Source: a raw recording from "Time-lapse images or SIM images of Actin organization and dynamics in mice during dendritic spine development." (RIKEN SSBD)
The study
Cultured dissociated mouse hippocampal neurons co-expressing Lifeact-EGFP (F-actin probe) and tagRFP-tagged VASP, an actin regulator, or a VASP deletion or mutant were imaged before, during and after transient latrunculin A, which sequesters actin monomers.

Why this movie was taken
It is one of five recordings, one per construct; here tagRFP-VASP lacks its EVH2 domain (ΔEVH2). Unmutated VASP is the reference and also got the drug; there is no untreated movie. Four panels show the same dendrites: top left, Lifeact-EGFP; top right, tagRFP-ΔEVH2; bottom left, an unidentified label, probably a volume marker; bottom right, merge of Lifeact (green) and tagRFP (magenta), overlap white. Channel identities are inferred. Panels are 82 µm wide (0.16 µm per pixel). 47 frames at a listed 60.1 s, nominally 0 to 46 min; true spacing and pauses are unverified. Dose, addition and washout times and culture age are unknown, as is whether images are single planes or projections. Contrast is fixed per channel (gamma 0.75), so brightness is not comparable between panels or movies. No bleach correction was applied here; black margins probably come from drift alignment.

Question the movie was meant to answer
How, if at all, do F-actin and ΔEVH2 in dendritic spines change over a transient latrunculin A treatment?

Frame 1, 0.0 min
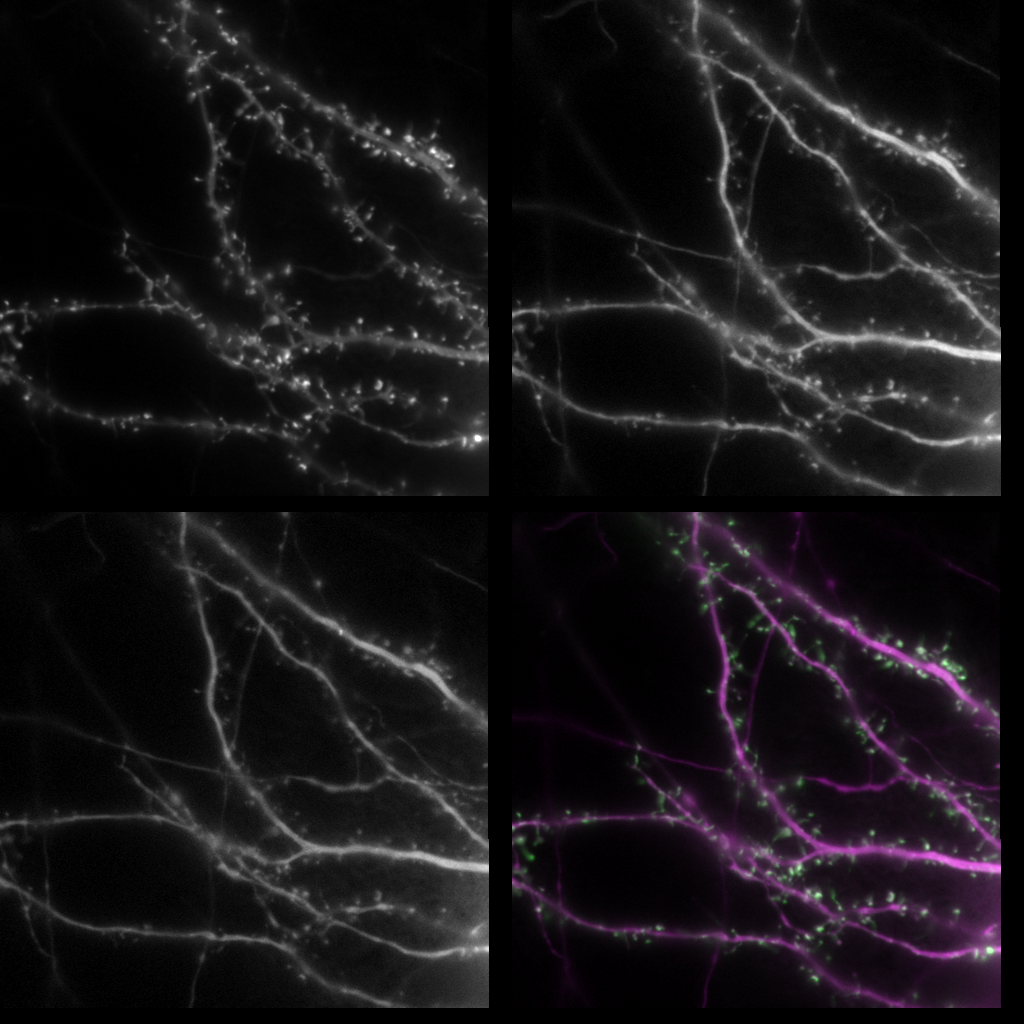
These hippocampal dendrites carry dense spines, the small protrusions that receive most excitatory synapses, and each spine is held in shape by a dynamic actin network. FRAP work elsewhere shows that most spine filaments turn over within minutes, adding monomers at barbed ends while older subunits come off. Latrunculin A sequesters those monomers, so filaments that keep disassembling cannot be replaced, and washout should let them regrow. VASP normally promotes barbed-end elongation and bundling through EVH2, which binds monomers and filaments and forms tetramers. ΔEVH2 keeps the EVH1 and proline-rich regions that bind partner proteins and profilin, so the test is whether these alone can hold it in spines, and whether its distribution follows F-actin.

The spines now look rich in F-actin, probably before the drug acts: Lifeact is concentrated in compact heads lining the dendrites, well above the shafts. ΔEVH2 instead fills the shafts and is only faint in most spines, closely matching the probable volume marker, and the merge separates Lifeact-rich heads from ΔEVH2-rich shafts. That pattern suggests a largely soluble protein that scales with cytoplasmic volume, although weak binding in spines is not excluded. Thin, spineless processes, probably axons, carry ΔEVH2 with little Lifeact.

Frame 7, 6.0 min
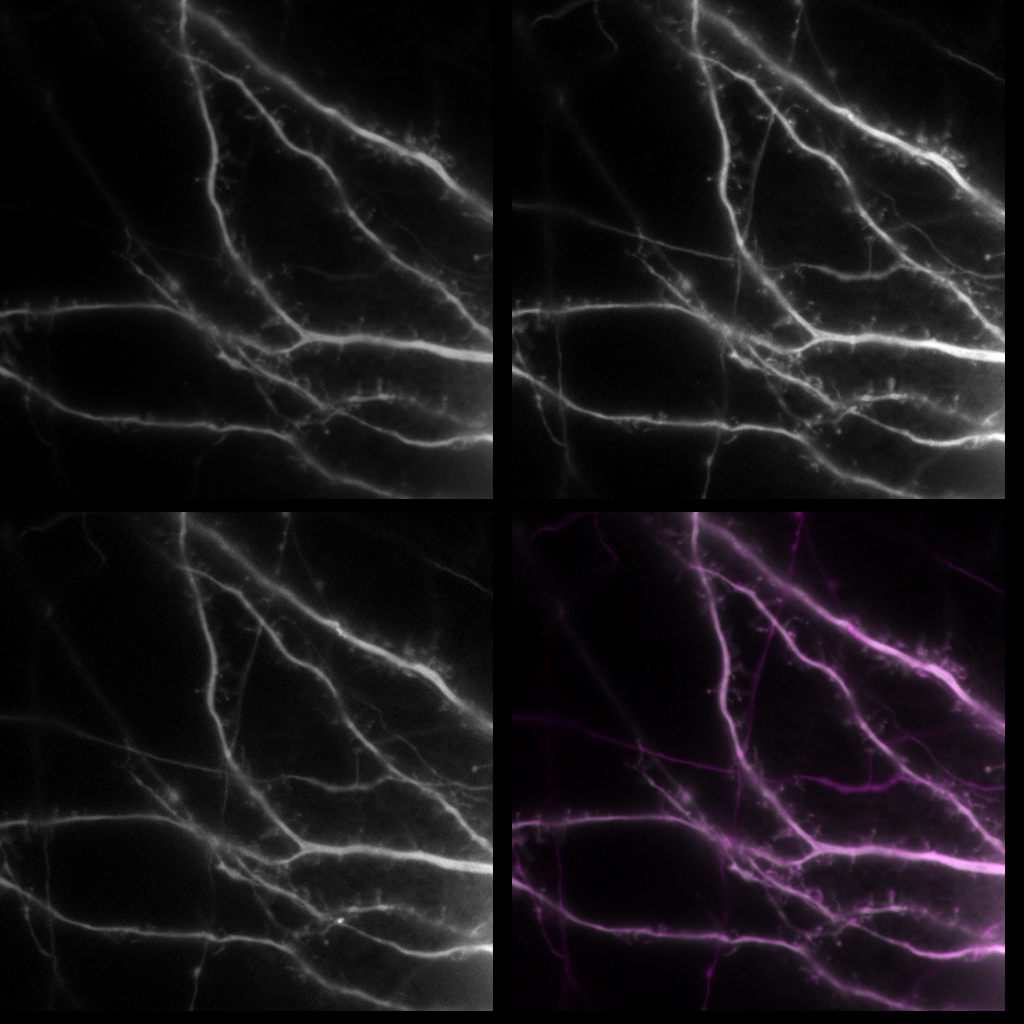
Latrunculin has now probably taken effect, and the spines have lost most of their F-actin. Lifeact stays concentrated in spine heads through 3 min, then by 4 min fills the shafts as a smooth, volume-like signal that holds to 6 min. The heads lose about a third of their Lifeact as the shafts gain about 70%, so the probe has redistributed rather than simply bleached. With monomers sequestered, existing filaments probably kept disassembling and freed the probe, which also binds G-actin. The loss falls within one nominal minute and leaves heads no richer in Lifeact, relative to shafts, than in the probable volume marker. Spines elsewhere hold a stable filament pool that turns over in about 17 min [PMC4122166], so either disassembly sped up here or an unrecorded pause hides a slower loss.

Many spines persist as faint protrusions in the ΔEVH2 and probable volume channels, so the loss of F-actin has not erased them. ΔEVH2 falls by only about a tenth in heads relative to shafts, and the probable volume marker falls alike, so heads probably shrank slightly without releasing bound ΔEVH2. This supports a mainly soluble protein. The probable axons stay Lifeact-poor even now, suggesting they contain little probe, perhaps because they belong to another neuron.

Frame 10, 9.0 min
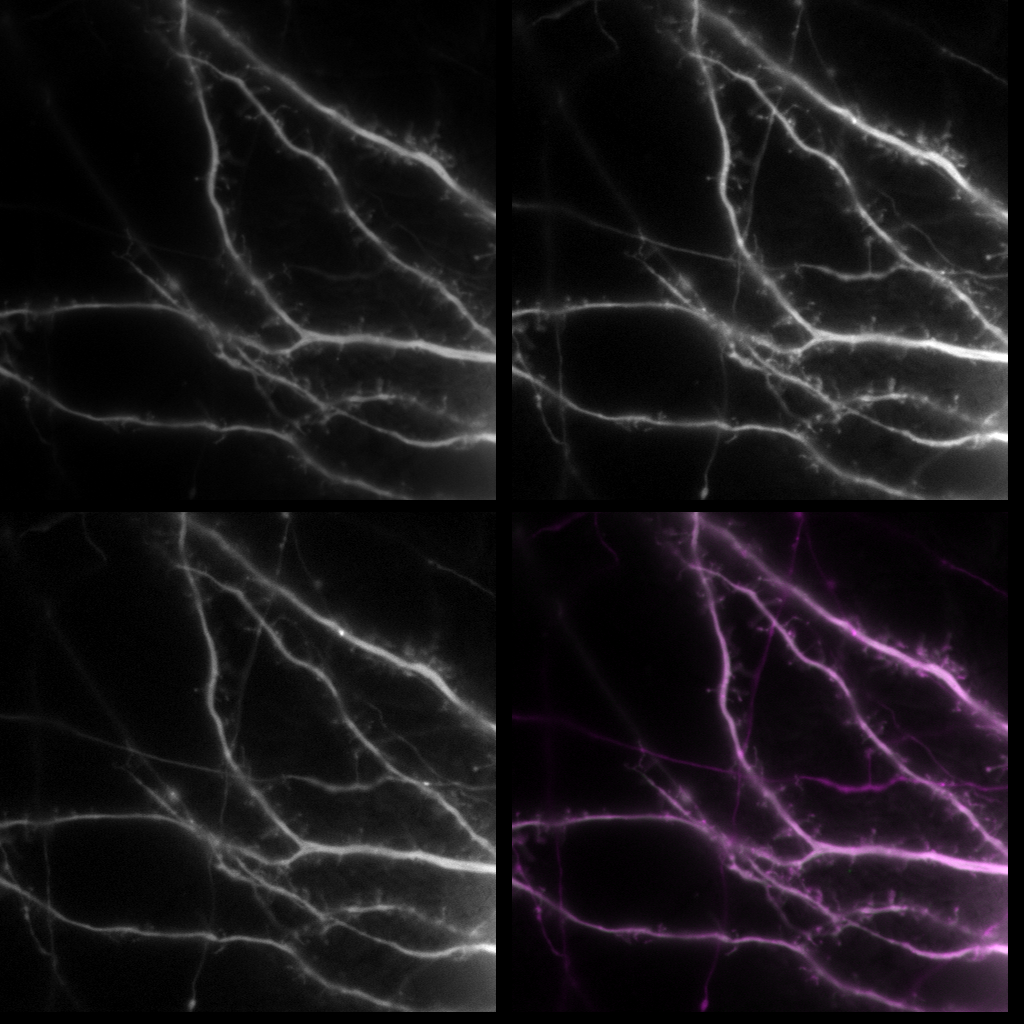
The spines remain in the low-F-actin state, with no sign of recovery by 9 min. Lifeact still fills the shafts and follows ΔEVH2 and the probable volume marker, without re-concentrating in heads. Filament loss has therefore reached a plateau, probably because too few monomers are free to support regrowth, so the drug is likely still acting. Most spines recognizable at 6 min are still present, including stubby and long-necked ones, so membrane and synaptic scaffolds may hold their shape for minutes without most of the F-actin.

One Lifeact-poor probable axon carries a swelling that shifts about 5 µm along it between 6 and 7 min, then stays nearly put. This could be microtubule-driven cargo or moving cytoplasm, though a different swelling coming into view is possible. A few bright ΔEVH2 puncta on the dendrites also appear in the probable volume channel but not with Lifeact. They are more likely vesicles or lysosomes than ΔEVH2 recruited to actin.

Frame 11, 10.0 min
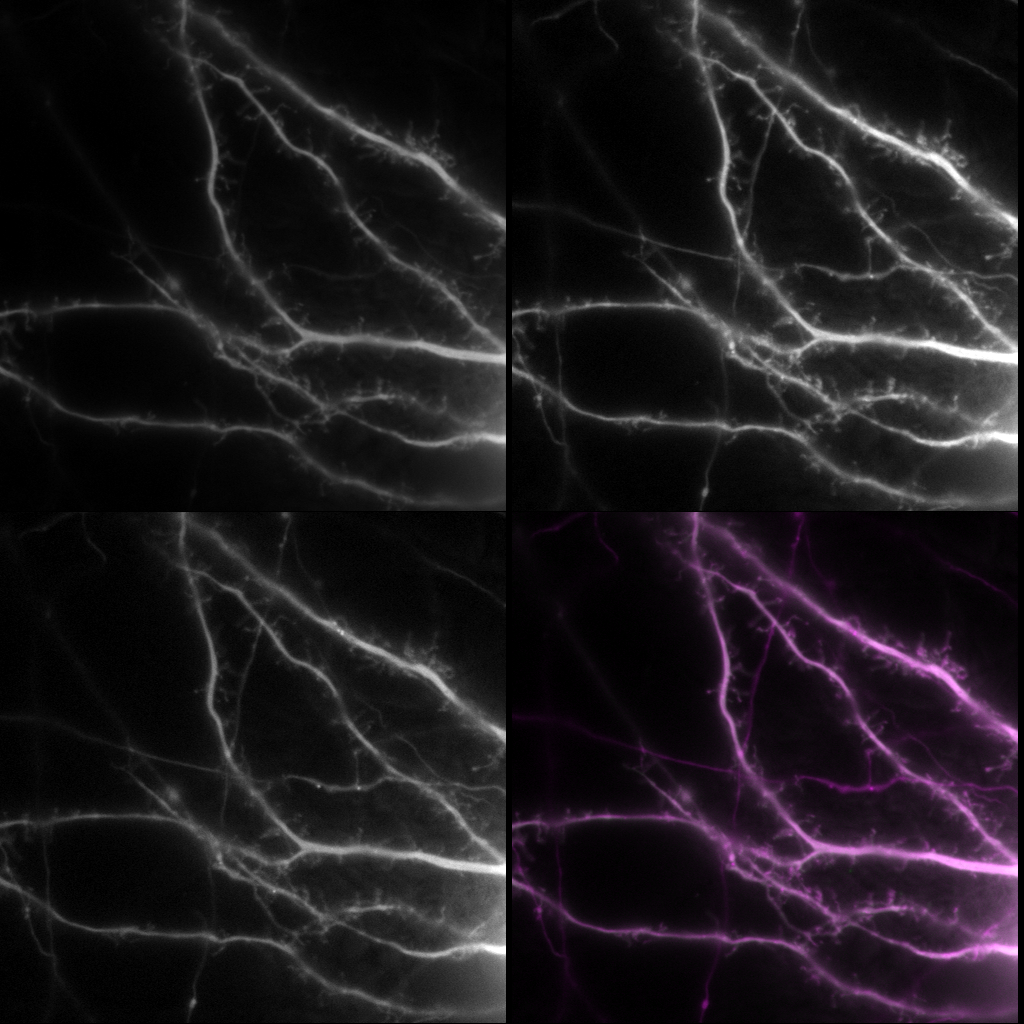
The spines are still in the low-F-actin state at 10 min. Lifeact fills the shafts smoothly and has not re-concentrated in heads, so net filament regrowth is not detectable and latrunculin is probably still holding monomers. Recognizable spines persist, including long-necked, hooked ones on the upper dendrites. They look crisper in all channels, but the alignment margin shifts at the same moment, so a focus change is more likely than spine growth.

The dendrites turn more magenta in the merge because Lifeact weakens relative to ΔEVH2 along whole shafts as well as spines. A uniform change like this does not point to further spine-specific actin loss; bleaching or refocusing could explain it. ΔEVH2 keeps its volume-like distribution.

The bright punctum on the upper dendrite fades, while puncta stand out at other sites in the ΔEVH2 and probable volume channels. This fits mobile vesicles, although refocusing could also reveal or hide them. The swelling on the probable axon stays put.

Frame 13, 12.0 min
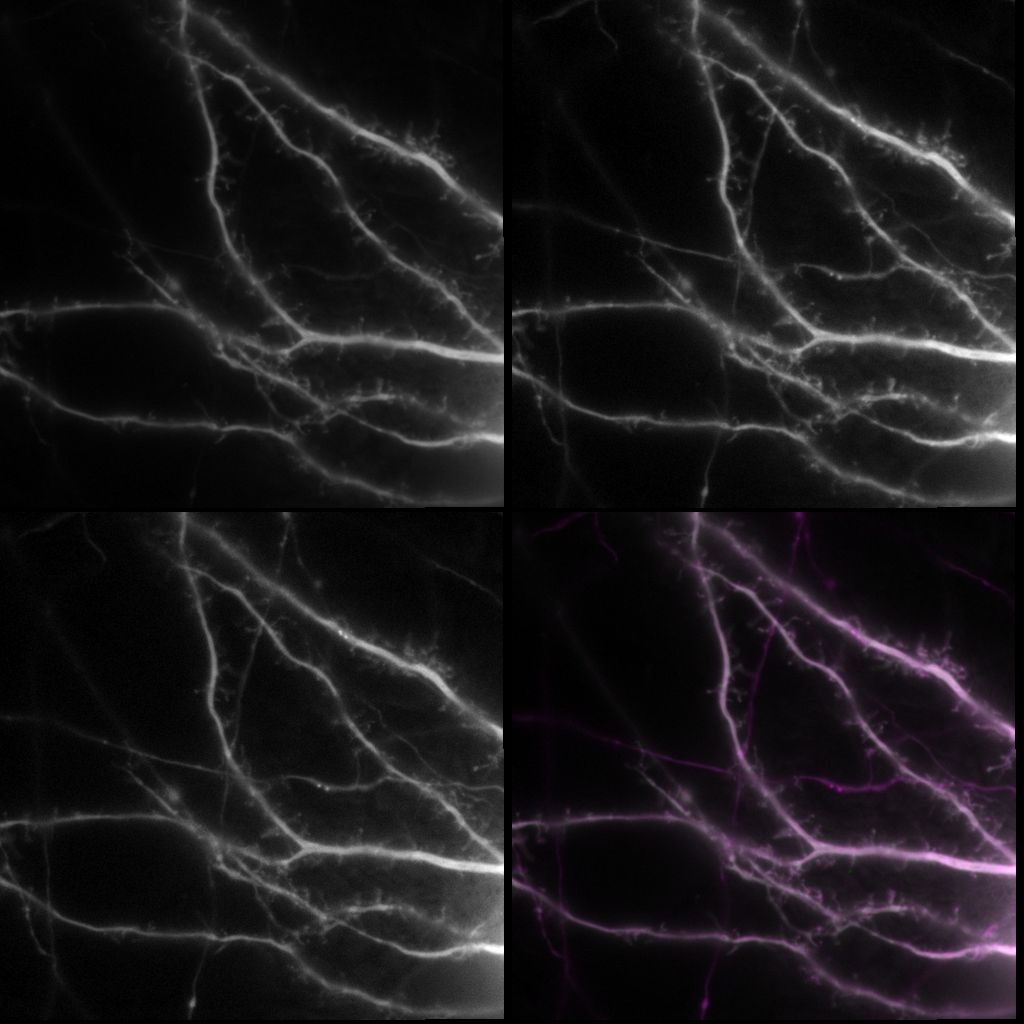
The spines remain in the low-F-actin state through 12 min. Lifeact still runs smoothly along the shafts without re-concentrating in heads, so net filament regrowth is still not detectable and latrunculin probably remains active. The long-necked, hooked spines on the upper dendrites and most other recognizable spines keep their form, so they have now lasted about 8 nominal minutes without most of their F-actin.

ΔEVH2 dims by about a fifth from 10 min, in shafts, spines and a Lifeact-poor process alike, while Lifeact and the probable volume marker change little. A uniform loss does not suggest release from actin, and the steady volume marker argues against focus drift or swelling. Because tagRFP dims in a similar way late in the low-F-actin state of the ΔEVH1 recording, the fluorophore's response to illumination or to a solution change is more likely than a property of this construct. Lifeact does not keep falling, which makes its bleaching a poor explanation for the shift in the merge at 10 min.

The ΔEVH2 punctum on the upper dendrite is visible again, and one stands out on the Lifeact-poor process while its neighbour fades. Both also appear in the probable volume channel, which still fits vesicles moving or passing through focus.

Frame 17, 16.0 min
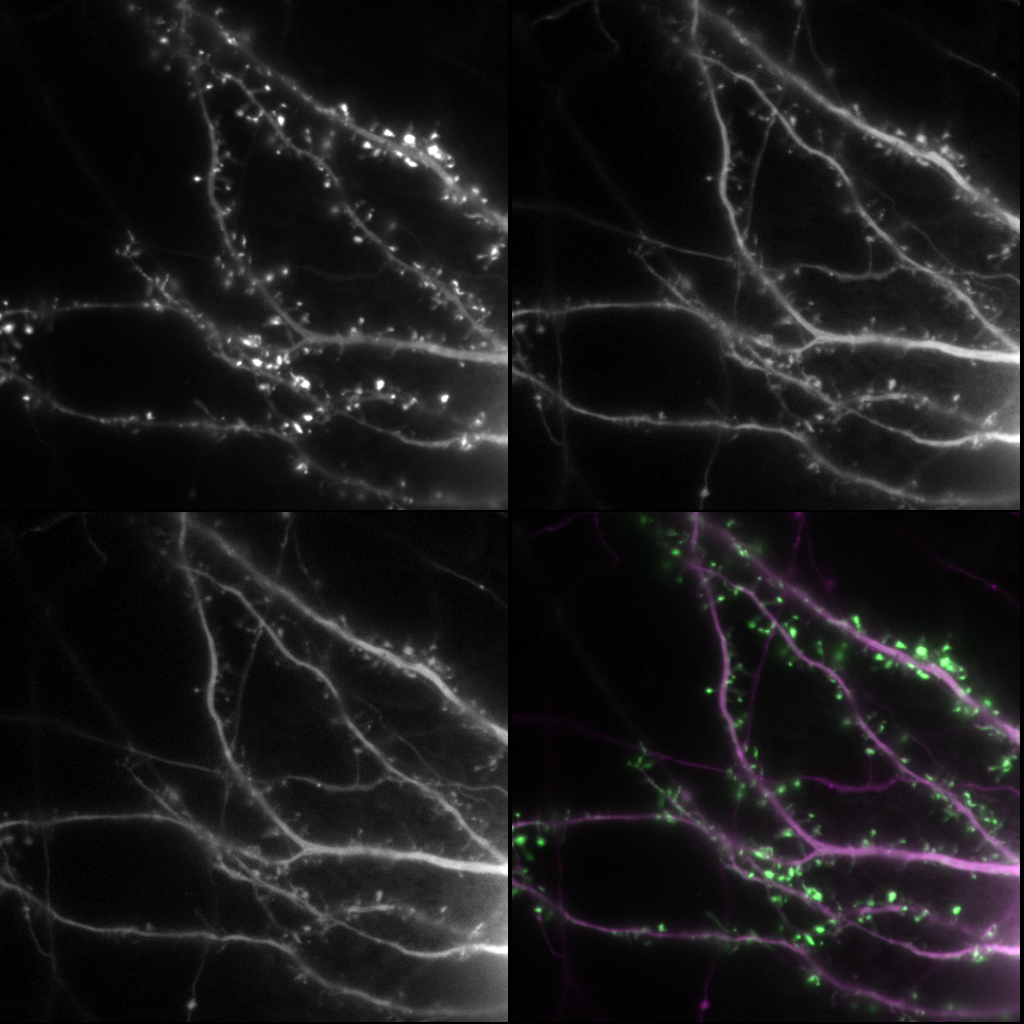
The spines are rapidly rebuilding their F-actin, most likely because latrunculin has been washed out and freed monomers can again join barbed ends. The low-F-actin state still holds at 13 min. By 14 min Lifeact reappears in many heads, and it brightens through 16 min as the shafts dim, so the probe is moving back from a diffuse pool onto filaments. Signal returns within spines that had persisted, such as the isolated one beside the middle dendrite, suggesting that the surviving scaffold, and perhaps residual filaments, guide regrowth.

The thin, hooked protrusions on the upper dendrites give way to compact heads, probably as new actin networks push the membrane outward.

ΔEVH2 still mainly fills the shafts, so the merge separates again. It rises modestly in some heads, but so does the probable volume marker, favouring larger head volume over strong recruitment to F-actin. Endogenous Ena/VASP proteins may support regrowth, so this does not show that EVH2 is dispensable.

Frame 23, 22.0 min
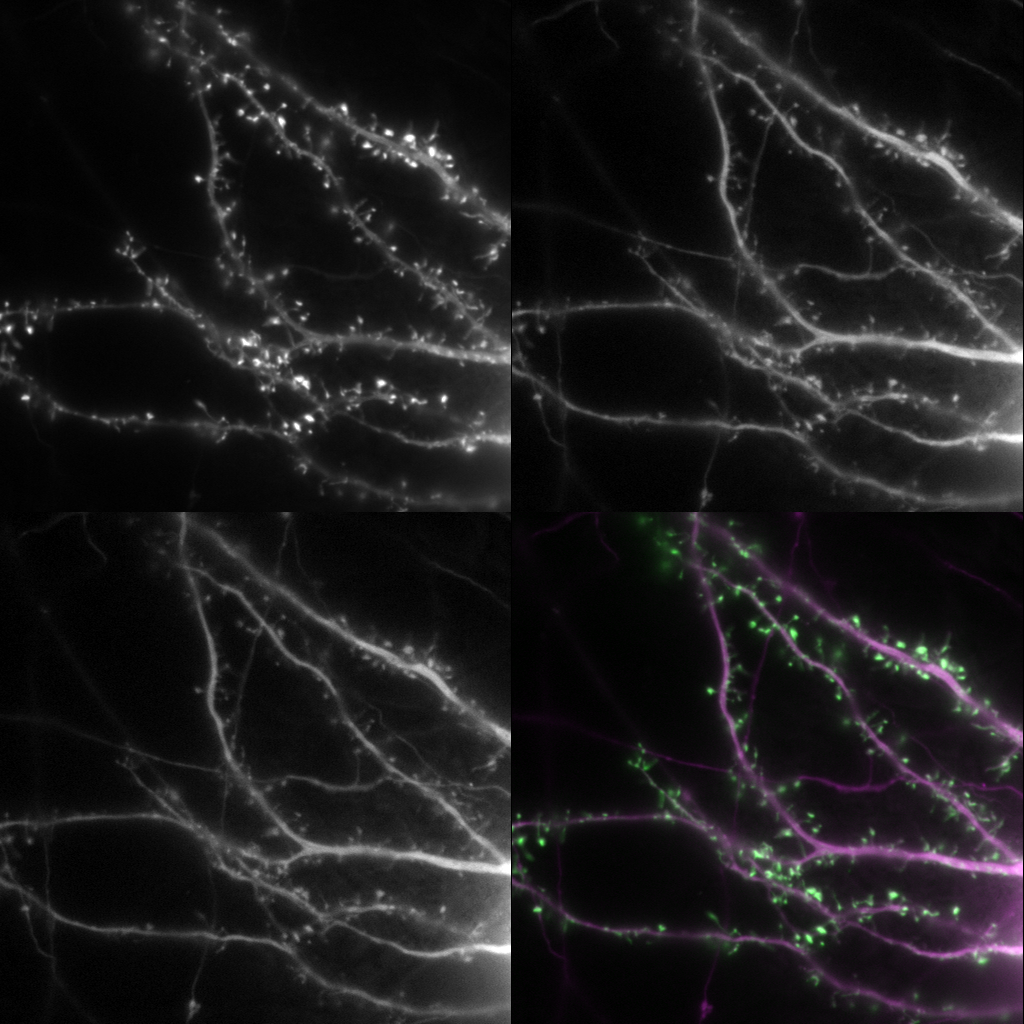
The spines finish their rapid regrowth at about 17 min and begin a slow relaxation, holding F-actin-rich heads while turnover continues. Lifeact stays concentrated in heads above the shafts throughout, and the isolated spine beside the middle dendrite keeps its signal, so latrunculin's block is probably largely relieved. From about 18 min the brightest heads dim modestly, by roughly a tenth to 22 min, while shaft Lifeact and the probable volume marker in the heads hold steady. The heads therefore keep their volume but lose some F-actin, which fits an overshoot of polymerization relaxing as disassembly catches up; bleaching or focus drift alone would not spare the shafts and the volume marker.

Smaller spines stay dynamic: slender, finger-like protrusions become clearer among the compact heads on the upper dendrite, and a thin one on the lower dendrite changes shape. Actin-driven protrusion is the likely cause, though sharper focus may reveal some of them.

ΔEVH2 still fills the shafts and resembles the probable volume marker, entering some heads without concentrating there as Lifeact does. Sustained F-actin therefore does not detectably draw it in, which supports a mainly soluble protein, though weak binding remains possible.

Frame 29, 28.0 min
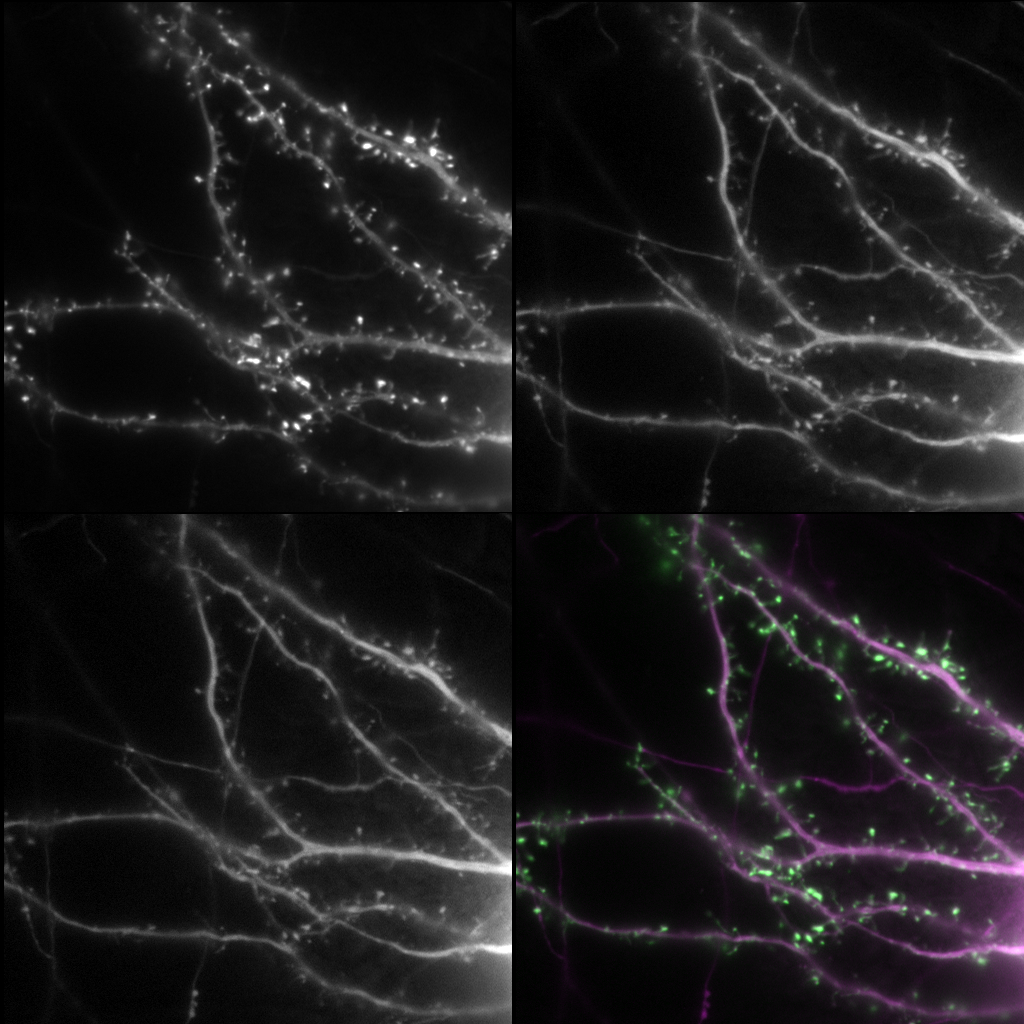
The spines hold their recovered F-actin from 22 to 28 min, so polymerization and disassembly now appear roughly balanced. Lifeact stays concentrated in heads above the shafts, with only a few per cent further loss, so the earlier dimming of the brightest heads has largely levelled off.

Individual spines still remodel within this balance. In the crowded region where the dendrites meet, a compact head extends sideways toward its neighbour between 27 and 28 min, so that the two form an elongated bar; Lifeact in the gap roughly doubles. ΔEVH2 and the probable volume marker enter the gap too, so the membrane moved with the actin, probably by local filament growth. The broad, partly ring-like Lifeact shape beside it has been there since regrowth began and keeps its outline. It may be actin arranged around one or more large heads, though overlapping spines could look similar.

ΔEVH2 still fills the shafts and follows the probable volume marker, without building up in heads despite many minutes of restored F-actin, which again argues against strong filament binding.

On a Lifeact-poor probable axon below the dendrites, the compact swelling becomes a beaded row several micrometres long. The change appears in both ΔEVH2 and the probable volume marker, so moving or redistributing cytoplasm or organelles is likelier than actin recruitment of ΔEVH2.

